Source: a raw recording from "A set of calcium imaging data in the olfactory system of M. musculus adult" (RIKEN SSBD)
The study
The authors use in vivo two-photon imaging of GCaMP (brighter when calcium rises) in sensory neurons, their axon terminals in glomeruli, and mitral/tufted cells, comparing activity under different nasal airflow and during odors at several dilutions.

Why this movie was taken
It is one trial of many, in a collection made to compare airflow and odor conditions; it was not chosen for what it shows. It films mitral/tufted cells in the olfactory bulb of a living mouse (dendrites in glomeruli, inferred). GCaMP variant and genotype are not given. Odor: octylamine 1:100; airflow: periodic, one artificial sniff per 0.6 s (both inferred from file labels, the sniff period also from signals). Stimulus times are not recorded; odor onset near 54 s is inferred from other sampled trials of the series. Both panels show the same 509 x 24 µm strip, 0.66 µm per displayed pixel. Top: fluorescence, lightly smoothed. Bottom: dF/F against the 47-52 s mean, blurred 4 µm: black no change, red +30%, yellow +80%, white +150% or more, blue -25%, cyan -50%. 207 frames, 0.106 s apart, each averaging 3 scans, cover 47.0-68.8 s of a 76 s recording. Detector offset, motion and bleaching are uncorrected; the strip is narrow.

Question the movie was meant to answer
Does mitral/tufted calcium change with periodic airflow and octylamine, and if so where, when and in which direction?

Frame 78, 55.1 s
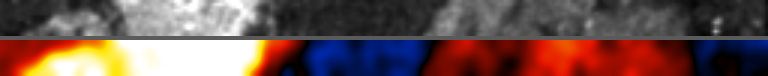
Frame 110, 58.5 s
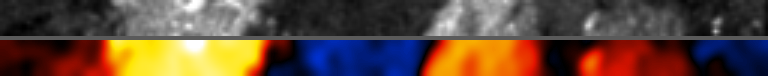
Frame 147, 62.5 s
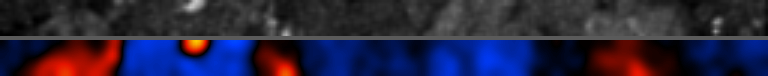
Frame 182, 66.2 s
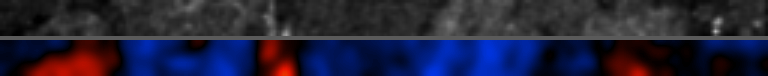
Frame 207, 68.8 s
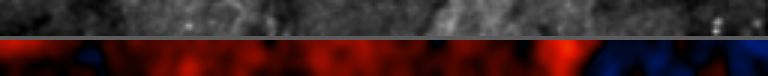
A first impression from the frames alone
A late-phase band gives an off response and is again the most raised tissue about 8 s after odor. Seen: this band does not follow either neighbour. At 52.5 s it is below its mean while both sides are above. At 55.1 s it is still raised as both sides fall. The notes measured about 50% near 61.1 s, when strong drive ended and other domains dropped. In the last frames it stands out again (66.9, 68.2 and especially 68.8 s, roughly +25-30%), with a sharp border against the domain beyond, which is below its mean. Note 10 did not describe this late rise. Inference: a separate small glomerulus, or a strip of juxtaglomerular cells, with late sniff phase, released from inhibition at odor end and perhaps left more excitable. The late frames sample a slowly drifting sniff phase, so part of the apparent growth may be timing.

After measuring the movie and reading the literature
One bulb strip flares when the odor stops
When octylamine ended, a strip about 35-40 micrometres wide in one mouse's olfactory bulb gave an extra calcium burst in 3 of 4 trials (strongest in the 2 with pulsed airflow) while its immediate neighbours fell; the claim that it stayed more active 8 seconds later did not hold up.

The reader combined two claims about a narrow strip of neuropil: an off response and a late rise. The late rise is not established in any of 4 trials. With sniff phase matched, peak heights before odor and about 8 s after odor end do not differ significantly (p=0.08 in this movie; 0.28, 0.8 and 1.0 in the others). The impression rests largely on one last frame, +23% at 68.8 s, other tissue has a higher mean, and the sharp border owes much to the domain beyond, whose airflow rhythm shifts by about 170 degrees after odor in 2 of 2 periodic trials.

The off burst is present in 3 of 4 trials. In both periodic trials, as the neighbours drop, the strip rises to +49% and +53%, above any of its odor-period peaks (+37% and +33%), for about half a second. In one continuous trial it reaches +24%, slightly above its odor maximum of +20% and its pre-odor maximum of +13%. In the other it reaches only +15%, no more than before odor (+16%), so that trial counts against a general rule. The edges are sharp, the gray panel agrees and motion does not explain it. Averaging and blur are too small to make it, but absolute percentages are uncertain because detector offset was not removed. It is not unique: far-left tissue also rises at odor end in both periodic trials, by less.

The strip lags its left neighbour by 0.15-0.17 s during odor but only 0.04-0.07 s in plain airflow, so it is late mainly under odor.

The cause is untested. Release from inhibition (about 40%) fits the timing, but the strip is never pushed below baseline during odor, which counts against it. A concentration effect is equally likely (about 40%): as odor washes out, the strip may pass through a preferred dose, and non-monotonic mitral/tufted glomeruli are reported as common (PMC11908152). A timed odor valve, varied odor duration, a dilution series and sensory-axon imaging would separate them; none was available. Whether it is a whole glomerulus, and which cells glow, is inferred.

The nearest paper opened is PMC3578271, which reports OFF responses in juxtaglomerular cell bodies. Mitral/tufted cells signalling concentration change are known, but increases at decrements were rare (PMC6397952). Left as new is a bounded strip of presumed mitral/tufted neuropil flaring at odor end under controlled airflow, in one field, one odor and 3 of 4 trials. The probable source paper (Iwata et al. 2017, inferred) could not be read, so it may already be shown there.

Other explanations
1. Concentration effect: the washing-out odor passes through a dose the band prefers. About 40%. For: the early odor peak (0.372 in main) is higher than the later ones (0.289); non-monotonic mitral/tufted glomeruli are reported as common (PMC11908152); explains the lack of suppression below baseline. Against: in trial 40 later peaks are as high as early ones (0.329, 0.315). Cannot be excluded.
2. Late response to the last strong sniff, no longer cut short. About 10%. Against: the peak is about 0.5-0.7 s after the last L peak, against the usual 0.15-0.17 s.
3. Juxtaglomerular OFF-cell neuropil or other labelled cells. About 7%; genotype not recorded.
4. Motion, focus or splice. Under 3%: registration shift 0.17 px or less in main (up to 0.6 px in trial 37, already there during odor), puncta stable. Slow focus changes in the continuous trials are not excluded.
5. Lasting excitability behind the late rise: about 5-10%; single-frame noise and the neighbour's rhythm shift explain it better.

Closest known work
Nearest: PMC3578271 (opened, passages): juxtaglomerular neurons in mouse bulb with OFF responses, verified with three odor durations. Same: calcium rise at odor offset near glomeruli. Differs: interneuron cell bodies, synthetic dyes. What is left as new: a sharply bounded band of presumed mitral/tufted neuropil doing this under controlled airflow, in 3 of 4 trials of one field.
PMC6397952 (opened, passages): mitral/tufted cells signalling concentration change; 46 of 49 such responses rose with increments and fell with decrements, so an increase at a decrement is the rare sign. Spikes, 2-fold steps.
PMC3610170 (opened, passages): apparent offset responses in mitral/tufted imaging in awake mice from sniff bursts. Here airflow is artificial and regular.
PMC11908152 (opened, passages): non-monotonic mitral/tufted glomeruli; supports rival 1.
PMC8059884 (opened, passages): glutamate input with prolonged decays after offset; no offset burst in the passages read. It cites rebound discharges in mitral cells (Balu and Strowbridge 2007, not opened).
PMC6597857 (opened, passages): inhalation-linked suppression; no offset burst in the passages read.

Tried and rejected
Late rise: tested by matching sniff phase (fitted period 0.598 s before and after odor) and by per-cycle peaks; not significant in 4 of 4 trials. Motion: rejected for the periodic trials.
Could processing have made the burst? The 3-scan average (0.106 s) is shorter than the 0.5 s event. The 4 um (about 6 px) blur cannot create a band of about 50 px between falling neighbours, and the unblurred-ratio gray panel shows the burst too. The colour decode has small residuals, and values are below the +150% clip. Detector offset is not subtracted, so absolute dF/F is uncertain: the gray panel reads about twice the colour panel (1.018 vs 0.486), and only the ordering is trusted. The narrow strip may clip a larger glomerulus, so size and shape are not known. The excerpt ends at 68.8 s, just at the last raised frame, so the late claim depends on where the clip was cut.
A windowed null (27 of 27 non-overlapping pre/post windows exceeded in every trial) is weak: it passes trial 38 too, whose burst does not exceed the overlapping pre-odor maximum, so it was not used as evidence.
Ten literature searches; coverage of open papers is partial.

